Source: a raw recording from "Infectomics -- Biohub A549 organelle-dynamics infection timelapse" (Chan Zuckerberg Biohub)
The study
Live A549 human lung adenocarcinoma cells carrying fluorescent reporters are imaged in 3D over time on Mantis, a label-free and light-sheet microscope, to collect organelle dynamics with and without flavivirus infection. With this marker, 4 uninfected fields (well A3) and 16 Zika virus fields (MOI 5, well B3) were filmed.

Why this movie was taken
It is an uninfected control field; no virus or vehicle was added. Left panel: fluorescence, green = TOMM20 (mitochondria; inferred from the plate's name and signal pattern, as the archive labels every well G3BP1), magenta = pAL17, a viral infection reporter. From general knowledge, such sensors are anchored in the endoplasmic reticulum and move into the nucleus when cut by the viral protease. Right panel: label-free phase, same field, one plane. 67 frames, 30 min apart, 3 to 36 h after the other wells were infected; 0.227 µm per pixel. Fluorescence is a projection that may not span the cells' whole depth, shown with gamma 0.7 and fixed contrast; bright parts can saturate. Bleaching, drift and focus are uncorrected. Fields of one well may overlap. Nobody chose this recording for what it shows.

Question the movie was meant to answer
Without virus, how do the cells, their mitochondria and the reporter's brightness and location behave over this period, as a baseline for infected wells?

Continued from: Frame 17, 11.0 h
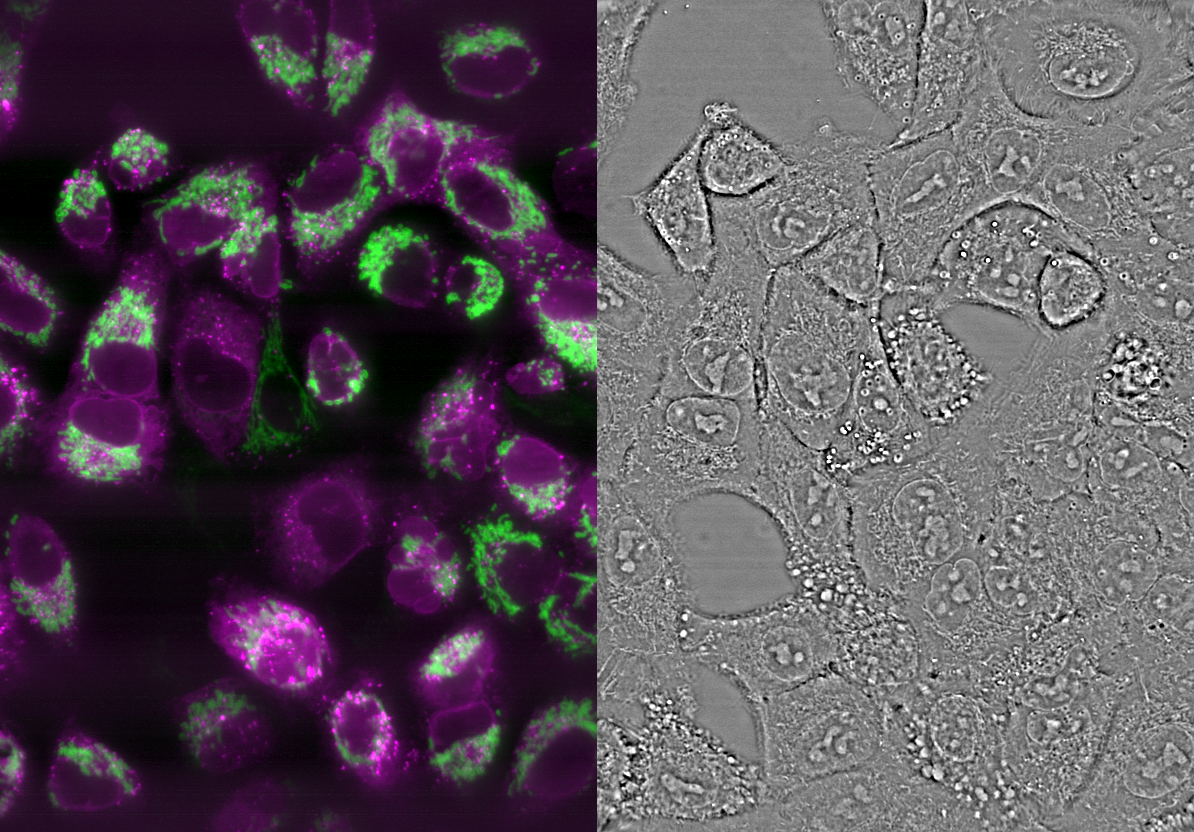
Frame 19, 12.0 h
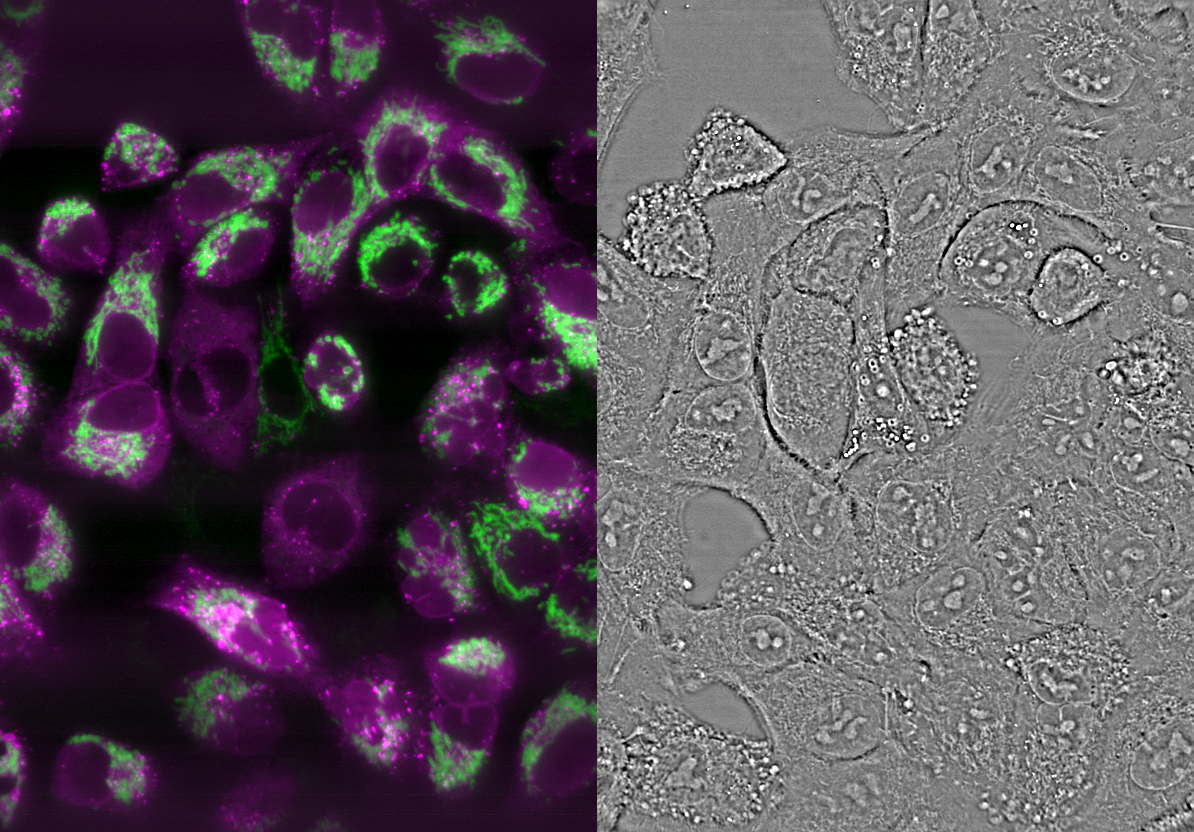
The large, weakly pAL17-labelled central cell is probably entering mitosis. It keeps nucleoli through 11.5 h, but by 12 h they have disappeared into a uniform granular interior and its borders have thickened. Its nuclear area still excludes most pAL17, yet a punctate strand now crosses it. ER or nuclear envelope folding inward, as happens in prophase of other cells, could explain this; a fold in an intact interphase nucleus is less likely given the lost nucleoli.

The two contracted cells at the upper-left gap are compact at 11.5 h, then by 12 h flatten behind granular, ruffled margins. They keep their nuclei, so this was reversible adhesion or contractility. The brighter pAL17-rich daughter elongates by 11.5 h, with mitochondria and puncta on one side of its nucleus, and the gap beside it narrows as lamella extends into it, suggesting migration. Other nuclei show no collective pAL17 rise.

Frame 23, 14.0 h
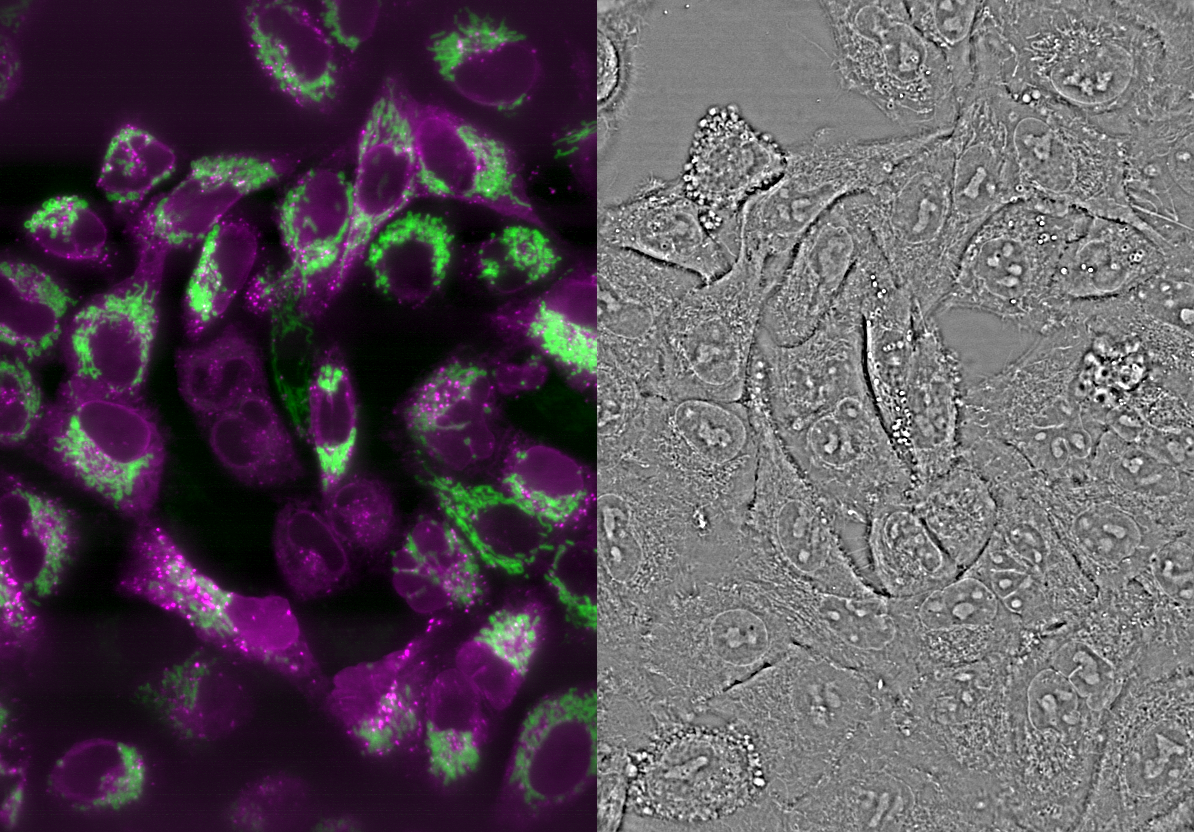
The uninfected sheet keeps cycling. The central cell had rounded by 12.5 h, with retraction fibres and a central slit excluding pAL17, so its suspected prophase was real. Two blebbing daughters are present by 13 h, flat with nucleoli by 14 h. The weakly labelled cell below it is spread at 12.5 h, round at 13 h and two daughters at 13.5 h. Both mothers had nuclei darker than their cytoplasm, and their daughters' nuclei, though rimmed by pAL17, have not filled by 14 h. Envelope breakdown and re-formation alone therefore do not concentrate pAL17 in nuclei; the earlier filling probably needs a cell-specific soluble pool.

The mitochondria-rich sister flattens again, and the rounded cell at the inner gap elongates with its mitochondria at opposite ends of the nucleus, probably as adhesions rebuild. Spreading or migrating neighbours close both lower gaps. The right-edge vesicular cell coarsens, further favouring death. Other nuclei show no collective pAL17 rise.

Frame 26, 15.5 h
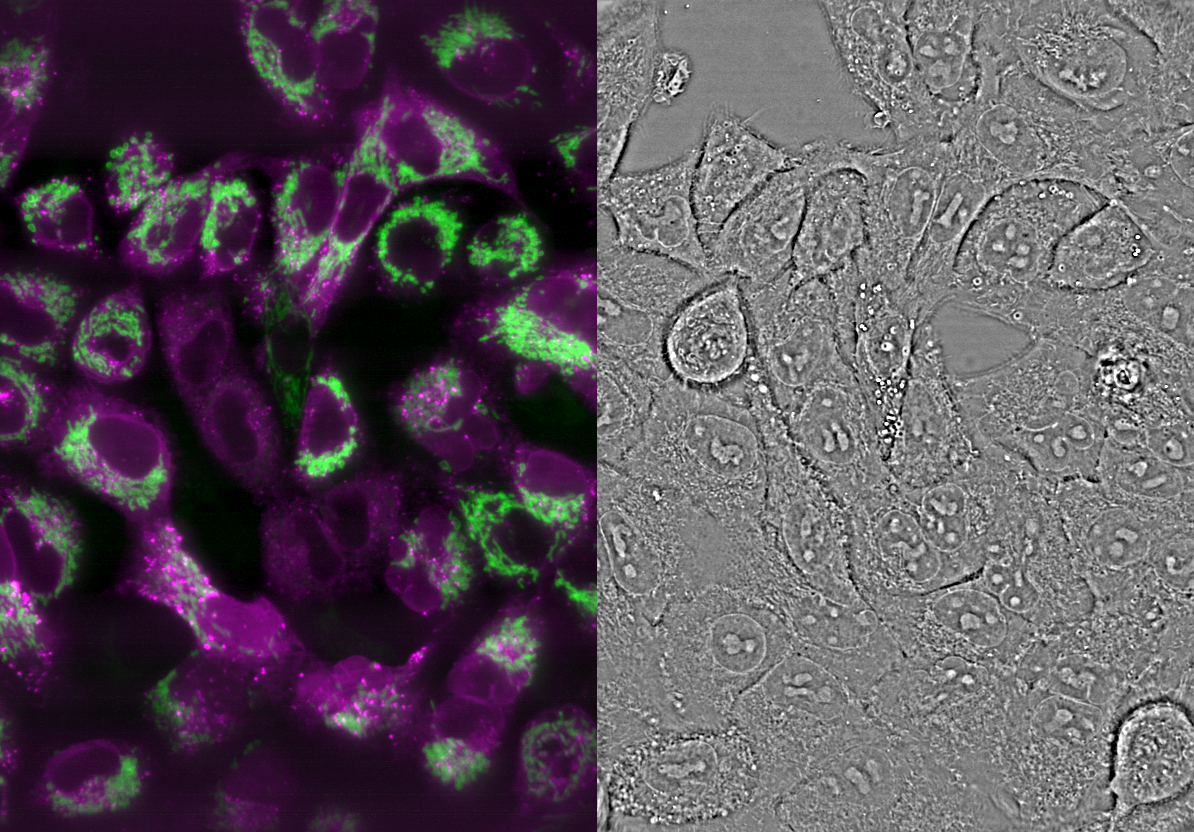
The uninfected sheet continues to send cells toward mitosis. The cell at the left with mitochondria wrapped around its nucleus is still spread at 14.5 h, draws in by 15 h and is a phase-bright teardrop by 15.5 h, its mitochondria crowding over the nuclear area. It is the upper half of the pair that looked like one binucleate cell at 3 h. Its lower partner stays flat with an intact, nucleolated nucleus meanwhile, so the two probably do not share a cytoplasm, since nuclei in one cytoplasm generally enter mitosis together. The lower-right cell contracts similarly between 15 and 15.5 h. Both contracting cells are probably entering mitosis, although neither shows a cleavage furrow or clear chromosome plate yet.

The two recently divided, weakly labelled pairs keep flattening, yet their nuclei remain unfilled by pAL17 about 2 h after division. This strengthens the idea that nuclear filling depends on a cell-specific soluble pool. At the inner gap, the elongated cell broadens and its mitochondria shift from the two poles into an arc around the nucleus; the compact cell above migrates up against its neighbour, and its mitochondria redistribute from one side.

The right-edge vesicular cell condenses further, consistent with death. Other nuclei show no collective pAL17 rise.

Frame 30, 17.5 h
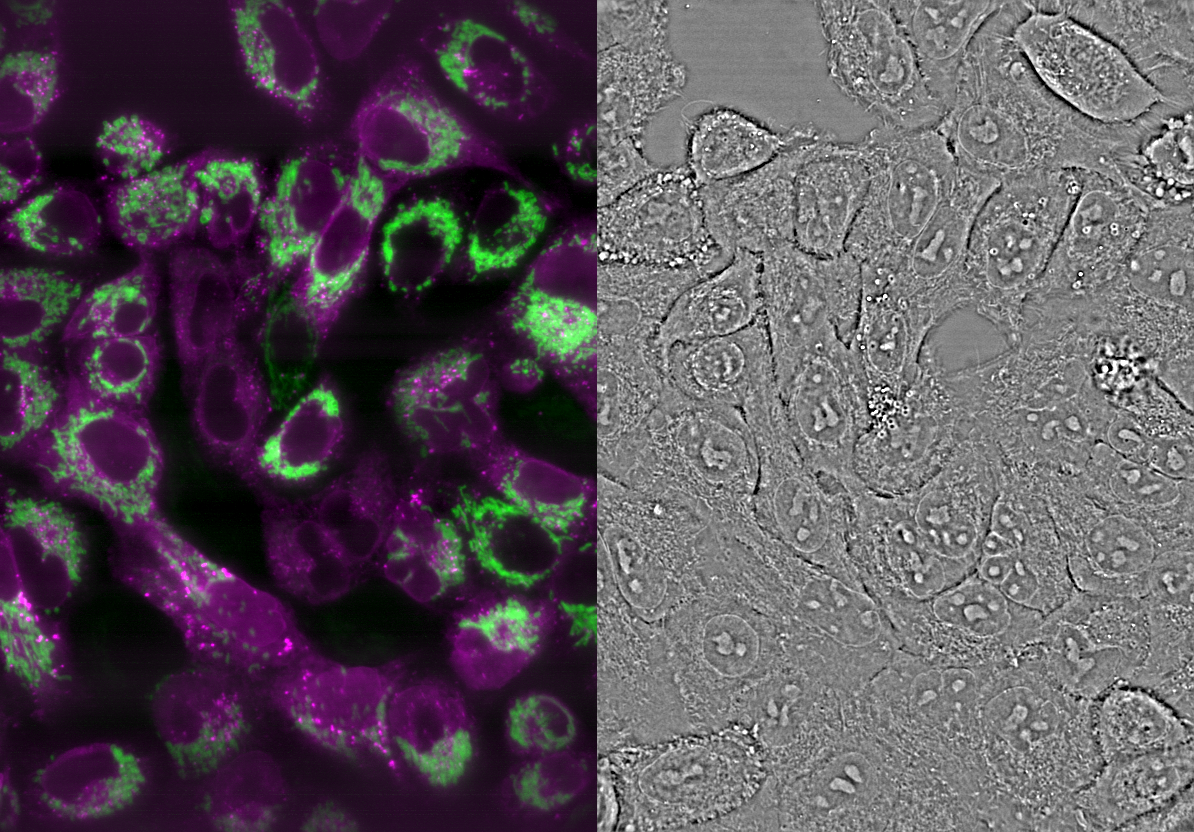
Both contracted cells complete division, confirming their suspected mitoses. The left cell is round at 16 h, two compact daughters by 16.5 h and flattening by 17.5 h, with mitochondria circling re-formed nuclei that contain modest pAL17. The lower-right cell splits into a heavily blebbing pair by 16.5 h; blebbing subsides by 17 h and the daughters begin spreading, so it accompanied cytokinesis rather than death.

A cell at the upper right, spread at 17 h, becomes thick and spindle-shaped within half an hour while retraction fibres hold it to the substrate. It is probably entering mitosis, though reversible contraction remains possible.

Cells at the upper-left gap alternate granular, ruffled margins with contraction, suggesting exploratory motility. The arc-mitochondria cell beneath the inner gap turns and rounds its nucleus. Near it, a cell keeps several pAL17-filled compartments, with mitochondria threaded between them; phase shows separate nucleoli-bearing nuclei or lobes, perhaps from an earlier faulty division. Elsewhere, nuclear pAL17 shows no collective rise.

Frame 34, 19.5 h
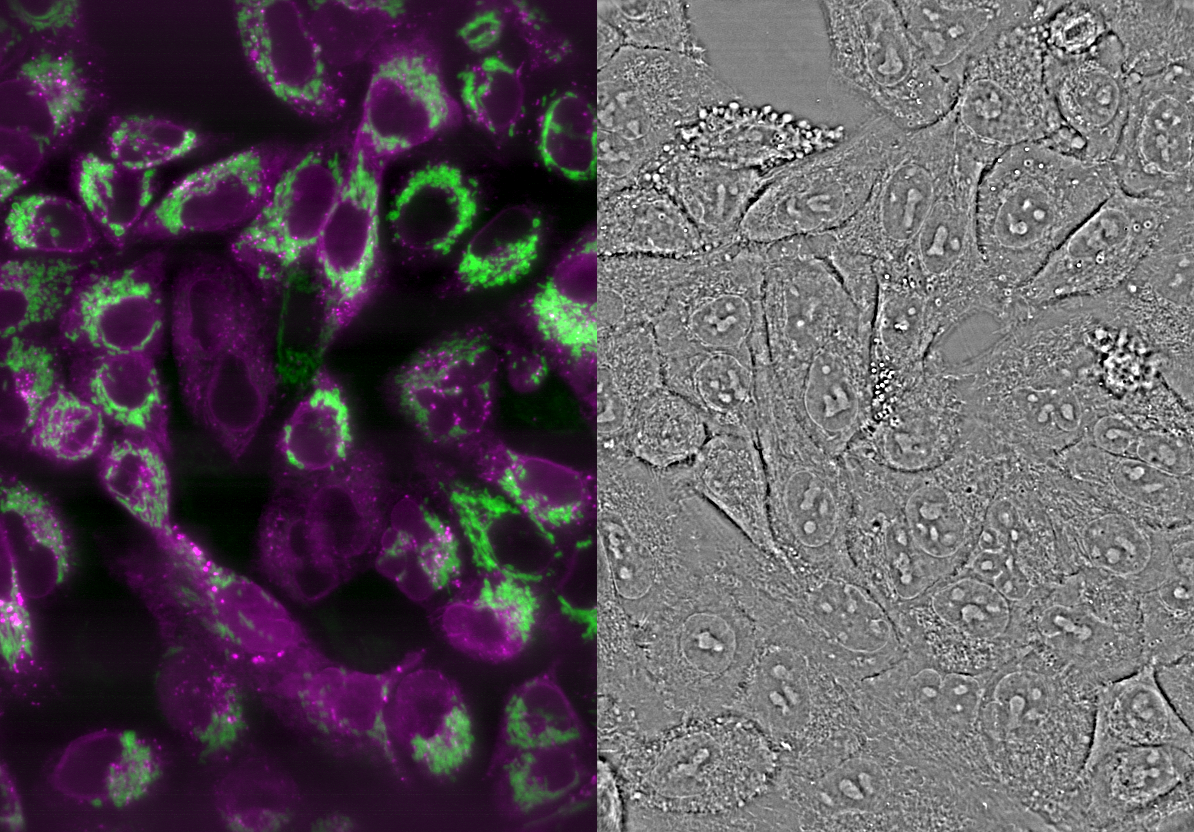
The uninfected sheet completes two more divisions. The upper-right spindle-shaped cell rounds by 18 h, confirming its suspected mitosis, and is a blebbing pair by 18.5 h. One sister is flat with nucleoli by 19.5 h while the other stays compact and phase-bright, so spreading again differs between sisters.

Below the recently divided left pair, a neighbour keeps a smooth, pAL17-filled nucleus through 18 h. By 18.5 h it has contracted and lost its nucleoli; its nuclear signal has become an irregular patch beside dark areas, and its mitochondria have spread through the cytoplasm. It is rounded at 19 h and two daughters at 19.5 h. Envelope breakdown, with condensing chromosomes excluding the reporter, probably explains this without protease. This neighbour is the lower half of the pair that looked binucleate at 3 h. It divides about 3 h after its partner, and each gives two daughters with one nucleus, so by then they were two cells rather than one binucleate cell.

At the upper-left gap, cells slide past one another and one elongates along the edge behind granular ruffles, fitting active migration. The lower-right daughters flatten further. Nondividing nuclei show no collective pAL17 rise.

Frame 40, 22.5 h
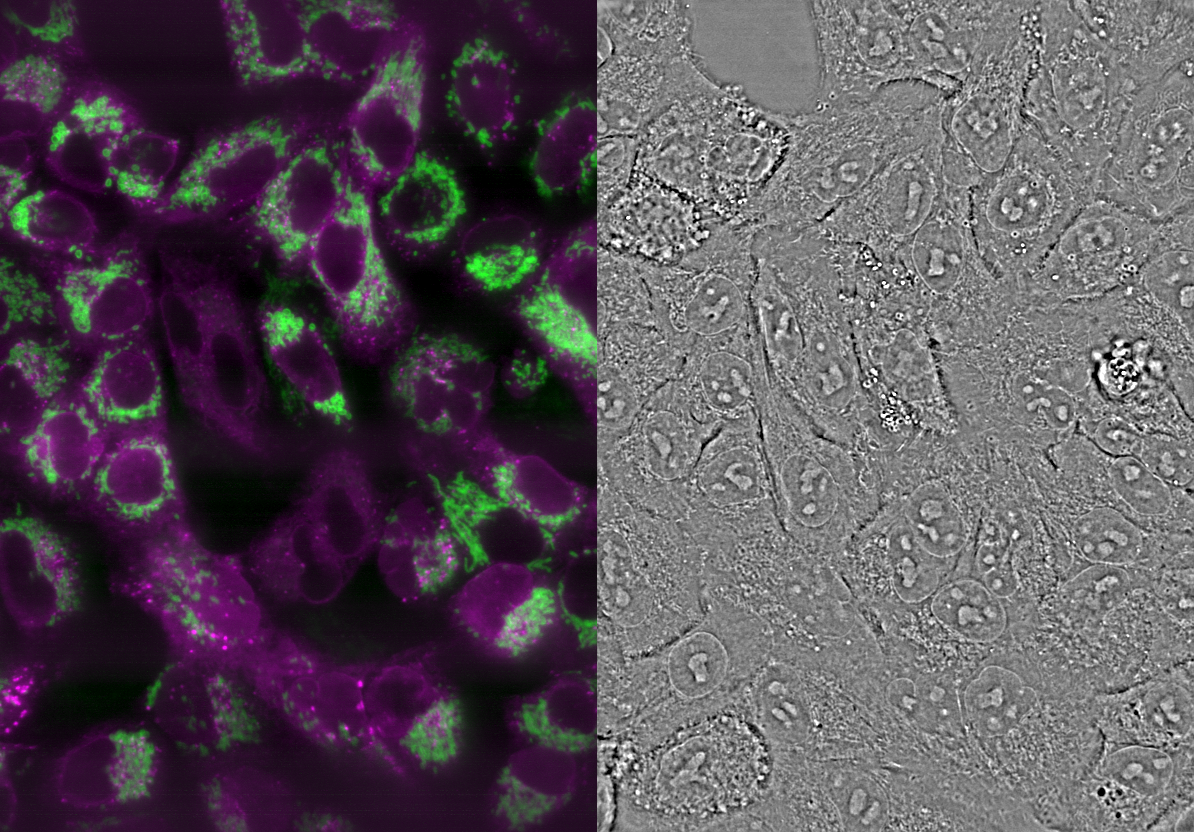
Mitosis pauses: no cell clearly rounds or divides between 19.5 and 22.5 h, so this interval shows spreading, movement and organelle rearrangement. The daughters below the left pair flatten quickly. Mitochondria cover their centres at 19.5 h, but by 20.5 h they ring smooth, pAL17-filled nuclei. Since their mother's nucleus was also filled, this fits re-import of an inherited soluble pool, although overlying ER could contribute. By 22.5 h those nuclei hold about 0.7 of the surrounding cytoplasmic signal, against 0.15 or less in the weakly labelled central daughters about 9 h after division, so their exclusion is not just a delay.

The arc-mitochondria cell elongates and migrates onto its dim neighbour, and its mitochondria shift to opposite ends of the nucleus by 22 h; between 20.5 and 22.5 h many of them appear as short beads and small rings. Spreading neighbours close the inner gap, leaving only the upper one. Ruffled cells at the upper-left gap keep crowding together, and their mitochondria look fragmented, some ring-shaped, a form linked to stress elsewhere.

The right-edge vesicular cell tightens into a phase-bright cluster yet retains TOMM20 signal; death remains likely but unproven. Nondividing nuclei show no collective pAL17 rise.

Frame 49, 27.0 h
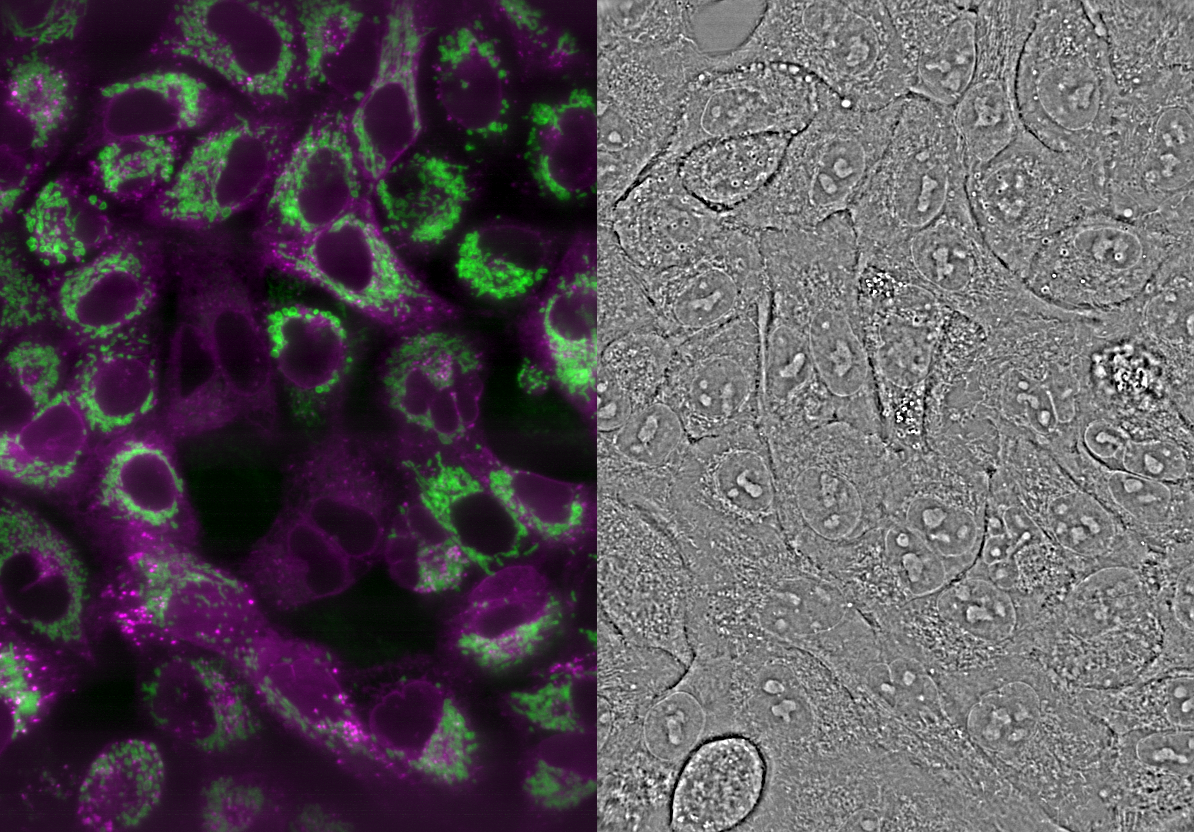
The uninfected sheet packs more tightly. Cells at the upper gap flatten forward over the interval and leave only a small opening, its area falling roughly sixfold, while one neighbour becomes compact and smoothly outlined.

The granular cell at the lower-left edge keeps a visible nucleus until about 26 h. By 27 h it is a phase-bright oval with mitochondria dispersed throughout and no distinct nucleus, probably entering mitosis, though no chromosome plate or furrow confirms it. No division completes.

In the arc-mitochondria cell, mitochondria leave the nuclear poles for a cap by 24 h, and the small rings and swollen spheres already present at 22.5 h become more conspicuous. In other cells, loss of membrane potential gives such ring-like profiles [PMC5762872], so this suggests cell-specific stress, perhaps from light, since many neighbours keep tubules. The vesicles around it belong instead to the dim, thin neighbour it overlaps, which has carried them at both ends since the start.

Some pAL17-filled nuclei darken slightly relative to their cytoplasm while others hold steady, opposite to protease release. A shrinking soluble pool could explain this, as could less overlying ER; a focus shift or bleaching may contribute. Nuclear filling is therefore variable even between divisions.

